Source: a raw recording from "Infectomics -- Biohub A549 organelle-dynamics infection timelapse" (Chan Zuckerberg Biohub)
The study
Live A549 human lung adenocarcinoma cells carrying fluorescent reporters were filmed over time on Mantis, a correlative label-free and light-sheet fluorescence microscope, in three conditions: uninfected, dengue virus (MOI 5) and Zika virus (MOI 5), with 81 fields each.

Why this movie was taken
It is one of the many fields of uninfected control well B2 (no virus or vehicle added), for comparison with the infected wells; it was not chosen for what it shows and may be uneventful. Left panel: fluorescence, green = CAAX-mScarlet (plasma membrane), magenta = H2B-IFP (nucleus). Right panel: label-free phase of the same field, one plane. 11 frames, 120 min apart, from 5 h to 25 h after the other wells were infected (taking the archive's 'hours post perturbation' as the first frame). 0.260 µm per pixel. The fluorescence is a projection that may not span the cells' whole depth, reduced in size, at fixed contrast with gamma 0.7; the brightest parts can saturate. Bleaching, drift and focus were not corrected. Fields of one well can overlap, so they are not independent replicates.

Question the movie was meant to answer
How do the shape, position, number and membrane and nuclear appearance of uninfected cells behave over these 20 h, as a baseline for the infected wells?

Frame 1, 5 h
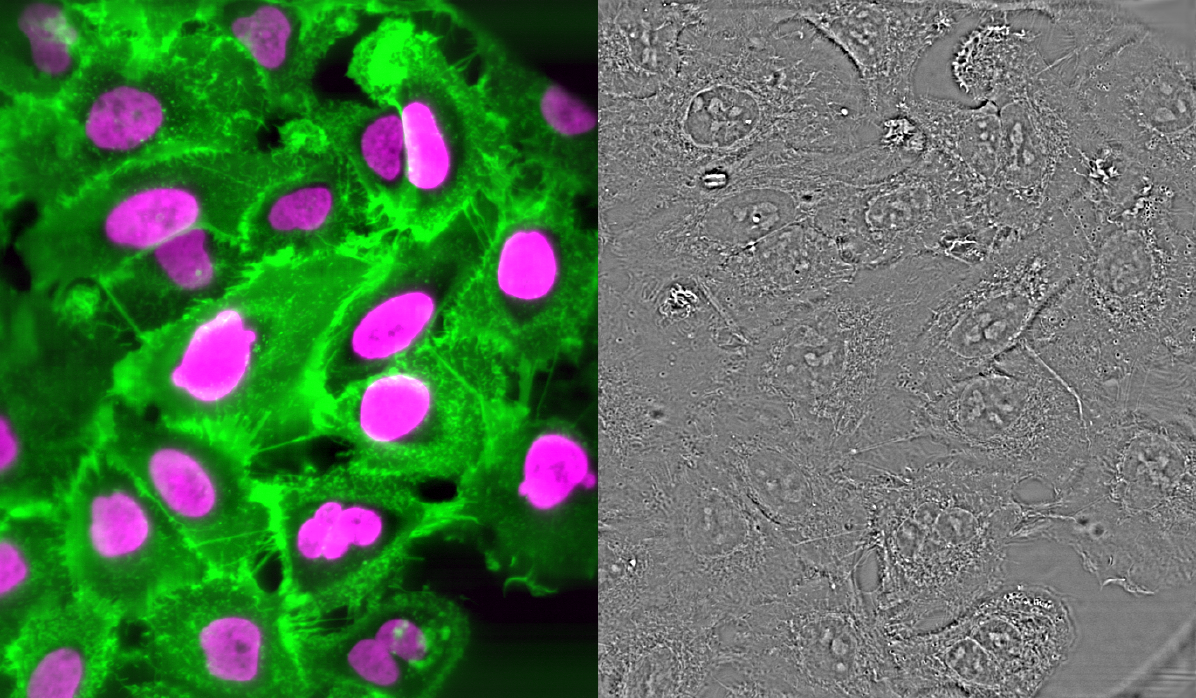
These are A549 cells, an alveolar epithelial tumour line that spreads, crawls and divides as a loosely joined sheet. The CAAX tail is lipid-modified, anchoring mScarlet mainly in the plasma membrane, so it reports edges, protrusions and folds, plus some internal membrane. H2B-IFP sits in nucleosomes and reports nuclear shape and chromatin condensation. Without virus, this well shows how much movement, division, death and nuclear irregularity the cells produce themselves, the baseline for judging dengue or Zika effects.

At 5 h the cells form a nearly confluent layer, with small gaps between neighbours and open substrate at the lower right. Most are flat and well spread; membrane is concentrated at ruffled or overlapping borders, and thin fibres span cells and gaps, probably filopodia or retraction fibres. The clear nuclei look interphase, with nucleoli in phase and no condensed mitotic plate. H2B level varies widely, even between touching nuclei, probably from uneven reporter expression, although saturation hides chromatin texture in the brightest. Several nuclei are lobed or budded, most strikingly in the lower middle, so such irregularity exists without infection, as is common in aneuploid tumour lines. Near the top, a compact, membrane-rich, granular mass without a nucleus abuts a cell with a bright nucleus, and phase shows a narrow neck between them. It is probably that cell's ruffled leading end, though a rounded neighbour or cell remnant is possible.

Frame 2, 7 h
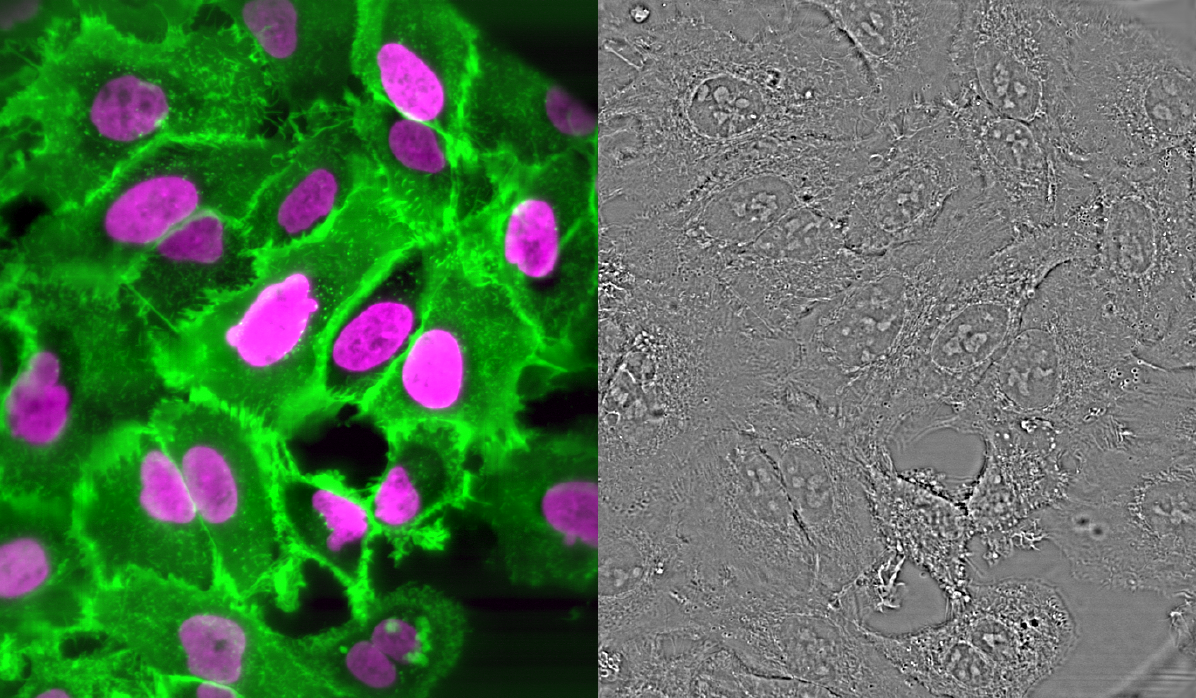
The cell with the deeply lobed nucleus has probably divided. Where it lay, two smaller cells now touch along a membrane-rich border, each with one small, jagged nucleus, and their combined H2B is close to the single nucleus's before. Mitosis typically takes about an hour in such cells, so rounding, chromosome separation and cleavage could all fit between frames. Irregular inheritance of chromatin from such a parent could explain the misshapen nuclei. No mitotic figure was caught, however, so an already multinucleate cell splitting remains possible. The cells here now cover less substrate, leaving wider gaps crossed by thick membrane strands, probably retraction tethers and persisting contacts, while their ruffled edges suggest incomplete respreading.

Elsewhere the sheet is remodelling. Two neighbours at the lower left have brought their nuclei side by side but keep a membrane between them, so they have not visibly fused. Near the top, the bright nucleus has advanced nearly 20 µm into the place of the compact membrane-rich mass, which has spread flat. The mass was therefore probably that cell's own leading end, into which the cell body moved, rather than a dying cell or remnant.

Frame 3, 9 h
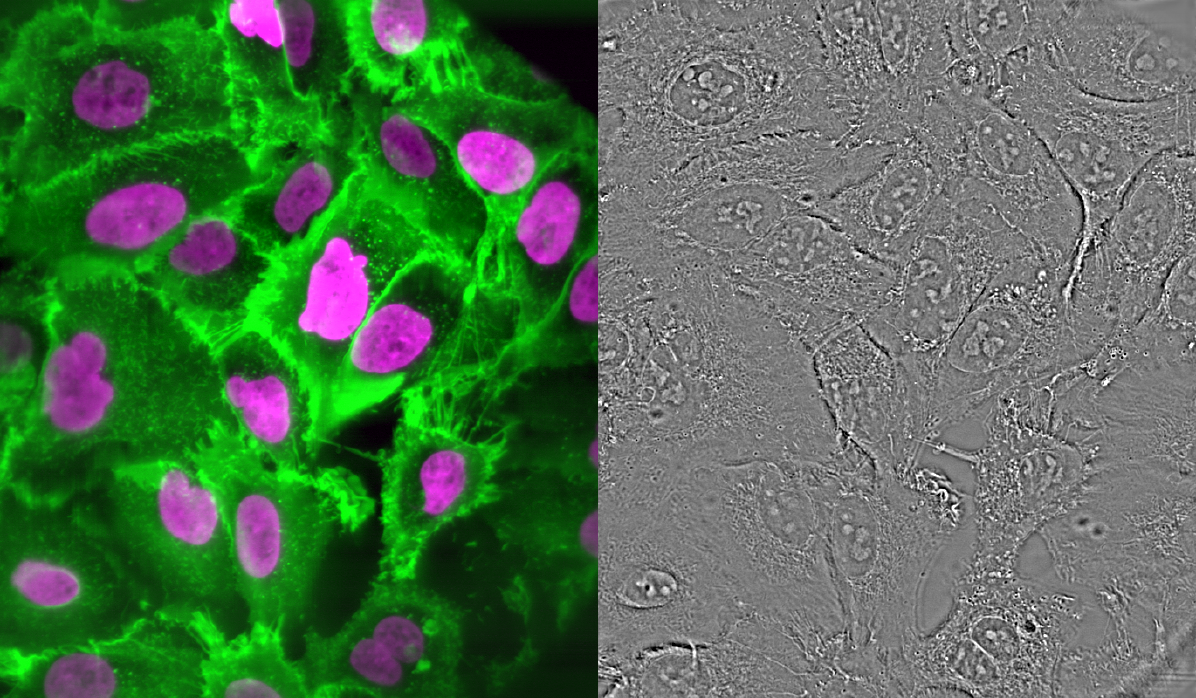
The two probable daughters are crawling apart and rejoining the sheet. The shared membrane border of 7 h is gone, and their nuclei, if I have matched them correctly, now lie more than two nuclear lengths apart. One cell has wedged in among its left-hand neighbours, while the other remains beside the gap. A thin CAAX tether crosses the open substrate between their regions, and a faint H2B thread curls out of the right nucleus on the side facing it. The thread is probably chromatin drawn out between sister nuclei, a chromatin bridge, which would strengthen the case for a recent, faulty division. Both nuclei remain irregular, the left more strongly lobed.

Next to them, the cell with the brightest H2B has rotated its nucleus but kept its buds, which suggests a lasting structural defect rather than brief squeezing. A broad, smooth membrane fan beside it reaches into the gap, probably a lamellipodium driven by actin. The smooth bright nucleus formerly there has left. A nucleus of fitting size and H2B level now lies some 55 µm away toward the top right, ahead of a thick strand and retraction fibres pointing back, so that cell probably crawled there; a neighbour arriving from the top is the alternative. The paired lower-left nuclei have separated, further evidence against fusion. No condensed mitotic or fragmented nuclei are evident.

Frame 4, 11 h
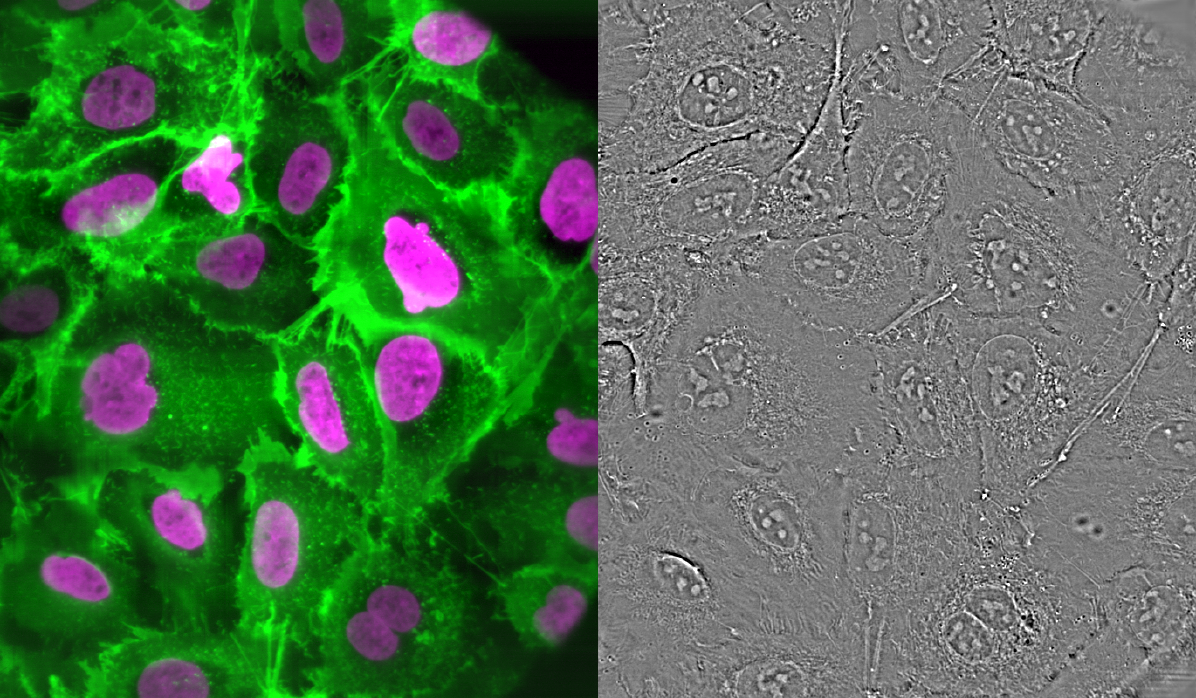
The sheet has closed the central gap by cells spreading and crawling into it. The smooth-nucleated neighbour of the brightest-H2B cell has moved down beside the old opening, and its broad membrane skirt now covers much of that substrate. The left probable daughter has shifted toward it. Its nucleus is now elongated with a less distinct lobe, so that part of its shape was probably plastic, whereas the brightest nucleus keeps its buds after further movement. The right daughter has left its place and cannot be traced securely. From the lower tip of the left daughter's nucleus, a faint straight H2B thread runs at least about 40 µm across neighbouring territory toward the lower right. This is probably the chromatin bridge, stretched as the sisters separate; in other cultured cells such bridges commonly last for hours of interphase and are pulled out by migration (PMC7347108).

Higher up, a cell with a very bright, deeply lobed nucleus has wedged between neighbours. It probably came from the top edge, where a similarly bright nucleus lay at 9 h, and a thick strand running back that way in phase may be its trailing tail. Squeezing could deepen its lobes, but saturation hides the chromatin.

The lower cell's two nuclear bodies now look rounder and abut without an evident membrane between them, suggesting a binucleate cell, perhaps from earlier failed cytokinesis.

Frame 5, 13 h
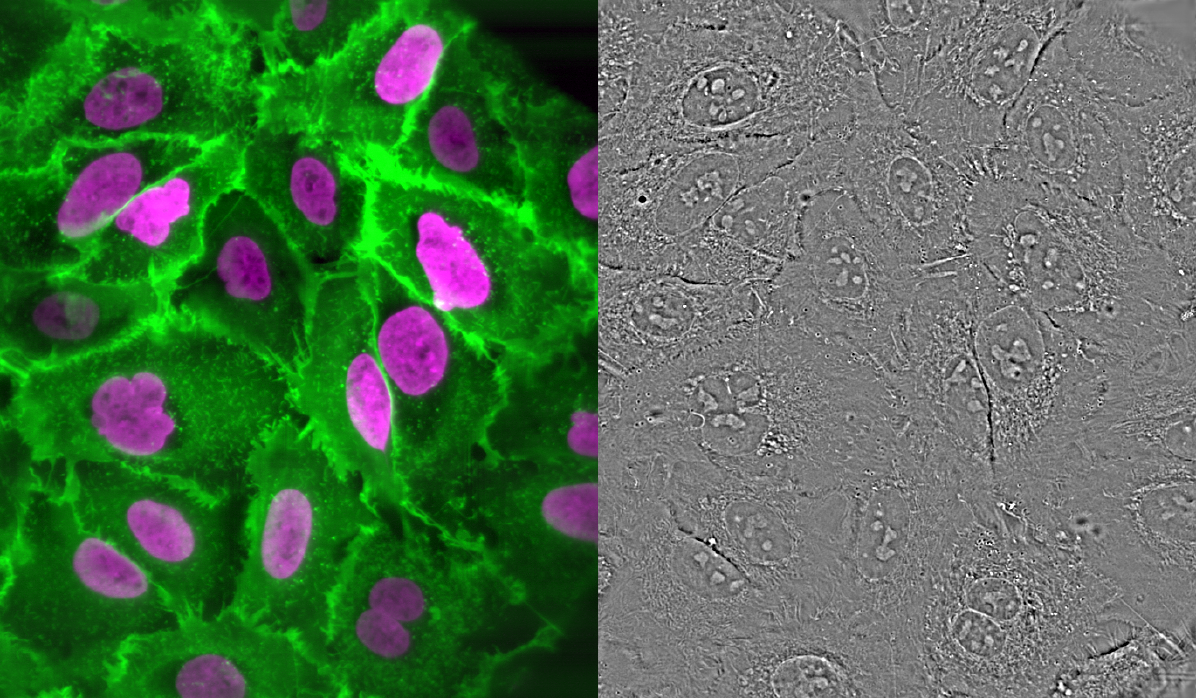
The sheet is tightening as cells spread into the remaining spaces. The cell that had wedged in higher up has settled: its thick trailing strand is gone from phase, and its H2B nucleus has shallower lobes at almost unchanged area, against a neighbour's nucleus with membrane between them. Release from squeezing probably eased the folding.

The left probable daughter's nucleus is now smooth and spindle-shaped along the shared border with its smooth-nucleated neighbour. Its earlier jaggedness was therefore largely reversible. An H2B thread still runs from its tapered lower end, however, so a chromatin defect persists and tension along the thread may help draw the nucleus into a spindle. The brightest nucleus has blunter buds but stays irregular, and the large nucleus at the left remains deeply lobed, so irregularities differ in persistence.

A small cleft above the left daughter, separate from the gap closed earlier, is bridged by short membrane fibres. At the lower left, one of the pair seen at 7 h now lies beside a different cell that moved in from the left edge, with a border between them; its former partner has stayed more than 30 µm away. Cells here thus exchange neighbours readily. The lower cell's abutting nuclei persist, favouring binucleation. No mitosis or death is evident.

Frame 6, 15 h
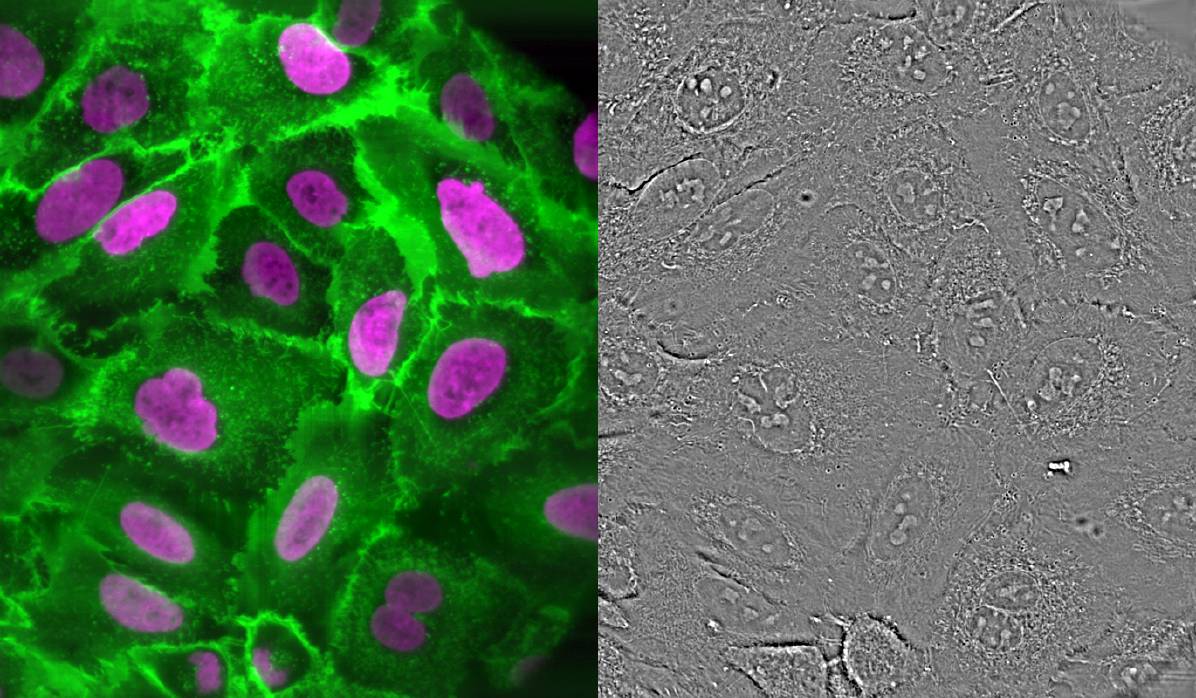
A second cell has probably divided, at the bottom edge. Where one broad, flat interphase cell lay at 13 h, two compact cells now sit side by side, each with a small nucleus, a dense CAAX outline and a strong phase edge. This suggests tall, contracted daughters that have not yet respread. Mitosis itself was again missed, and because the edge cuts off part of both cells, arrivals from outside remain possible.

The left probable daughter of the first division has moved away from its smooth-nucleated neighbour, up into the small cleft bridged at 13 h, which is now closed. Its nucleus has changed from a spindle to a teardrop tapering forward, probably deformed by crawling between neighbours, and the H2B thread still trails from its rear. The cell that wedged in higher up now has a smooth oval nucleus, so its deep lobes were also largely reversible. By contrast, the brightest-H2B nucleus keeps its buds, the large left one its clefts, and the probable binucleate cell its abutting pair.

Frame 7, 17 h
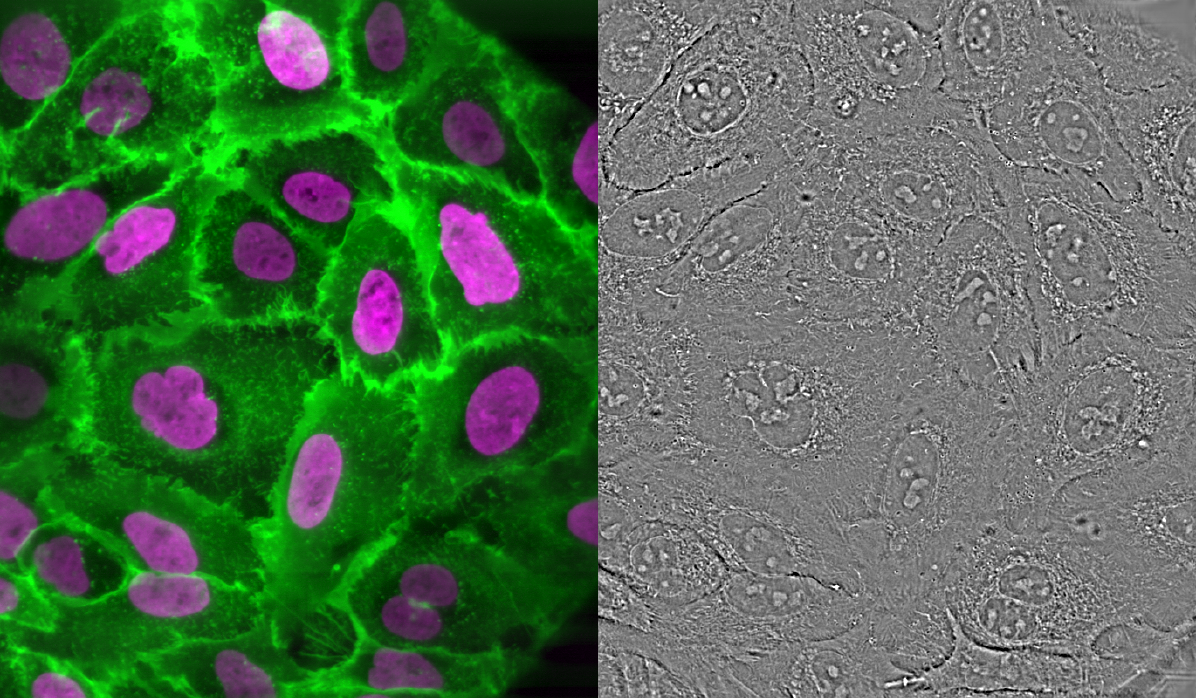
The central cells are settling into closer contact, while their neighbours still slide and overlap. The left probable daughter of the first division has broadened against its neighbours, with serrated CAAX-rich borders that probably combine filopodia and overlapping edges. Its nucleus has relaxed from a teardrop to a smooth oval, as expected if crawling had deformed it. The brightest-H2B nucleus keeps a small bud and angular corners, and the large left nucleus keeps its clefts.

At the lower left, several nuclei now occupy an area where none were clear at 15 h, mostly suggesting immigration across the field edge. The compact pair at the bottom is gone; broader nuclei nearby could be those cells respread, but I cannot match them, so that division remains unconfirmed. A fibre-crossed opening has appeared beside them, so gaps can reopen.

A short CAAX bar now lies at the contact between the probable binucleate cell's nuclei. It resembles the bright internal clusters beside these nuclei in earlier frames more than a border, because no line extends from it to the cell edge. An internal membrane pool caught between the nuclei is likelier than an intervening membrane, so binucleation still stands.

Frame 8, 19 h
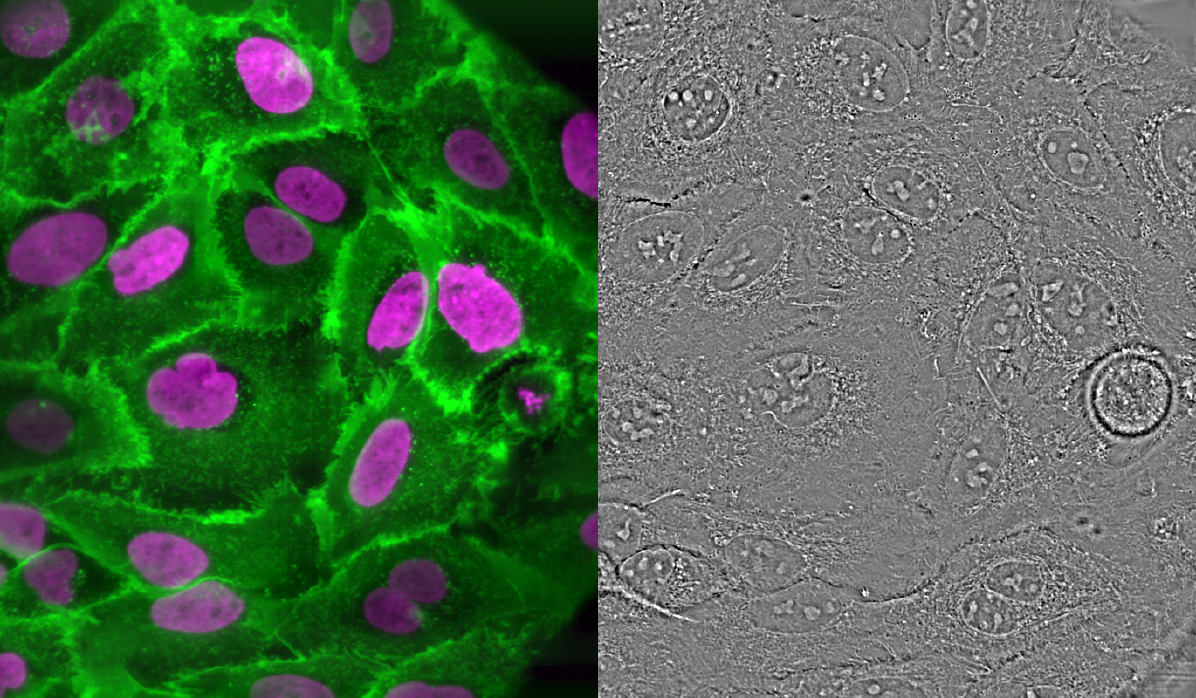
The cell below the brightest-H2B cell has entered mitosis, the first division caught in progress here. At 17 h it was flat with a smooth oval interphase nucleus; now it is a sphere with a strong phase rim, and its H2B is a small, irregular, condensed clump. This fits prometaphase or metaphase, when cortical actomyosin and osmotic pressure round the cell and adhesions are reduced. Thin CAAX fibres around it are probably retraction fibres anchoring it. Early death could also condense chromatin, but neither blebs nor scattered fragments are evident; the projection may miss part of this tall cell.

The brightest-H2B cell has moved against the left probable daughter, so their nuclei now flank a CAAX-rich border; its buds persist. The large left nucleus looks more deeply cleft.

Cells have covered the opening near the bottom. The lower cell's paired nuclei share one granular cytoplasm in phase, with CAAX brightest only at their notch, again favouring binucleation.

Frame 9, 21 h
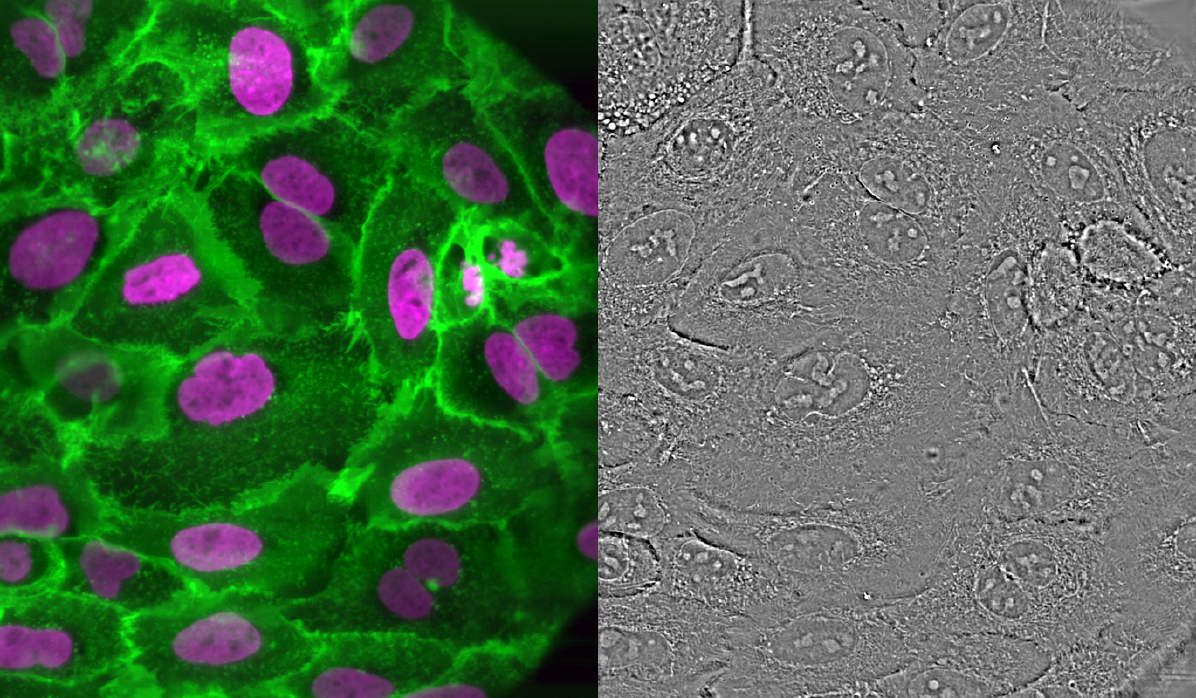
Two neighbouring cells have probably divided. The rounded cell of 19 h is gone, and beside its place lie two decondensed nuclei flanking a thin CAAX-rich border, with nucleoli in phase, as expected of daughters that have completed cytokinesis and flattened again. This supports mitosis over death. The brightest-H2B cell is no longer recognisable. Close to its former place, two compact cells with strong phase rims and dense CAAX hold small, lumpy, still-condensed H2B masses, probably telophase or very early G1. I cannot exclude the rounded cell having produced this compact pair, but that would leave the smooth pair unexplained, short of arrivals.

If the assignment holds, the budded nucleus did not prevent mitosis. A small separate H2B body by the right compact mass could be a missegregated chromosome or micronucleus; early apoptosis is less likely given the matched pair.

The large left nucleus has turned and its clefts look shallower, so they too are partly plastic. The probable binucleate cell keeps its paired nuclei.

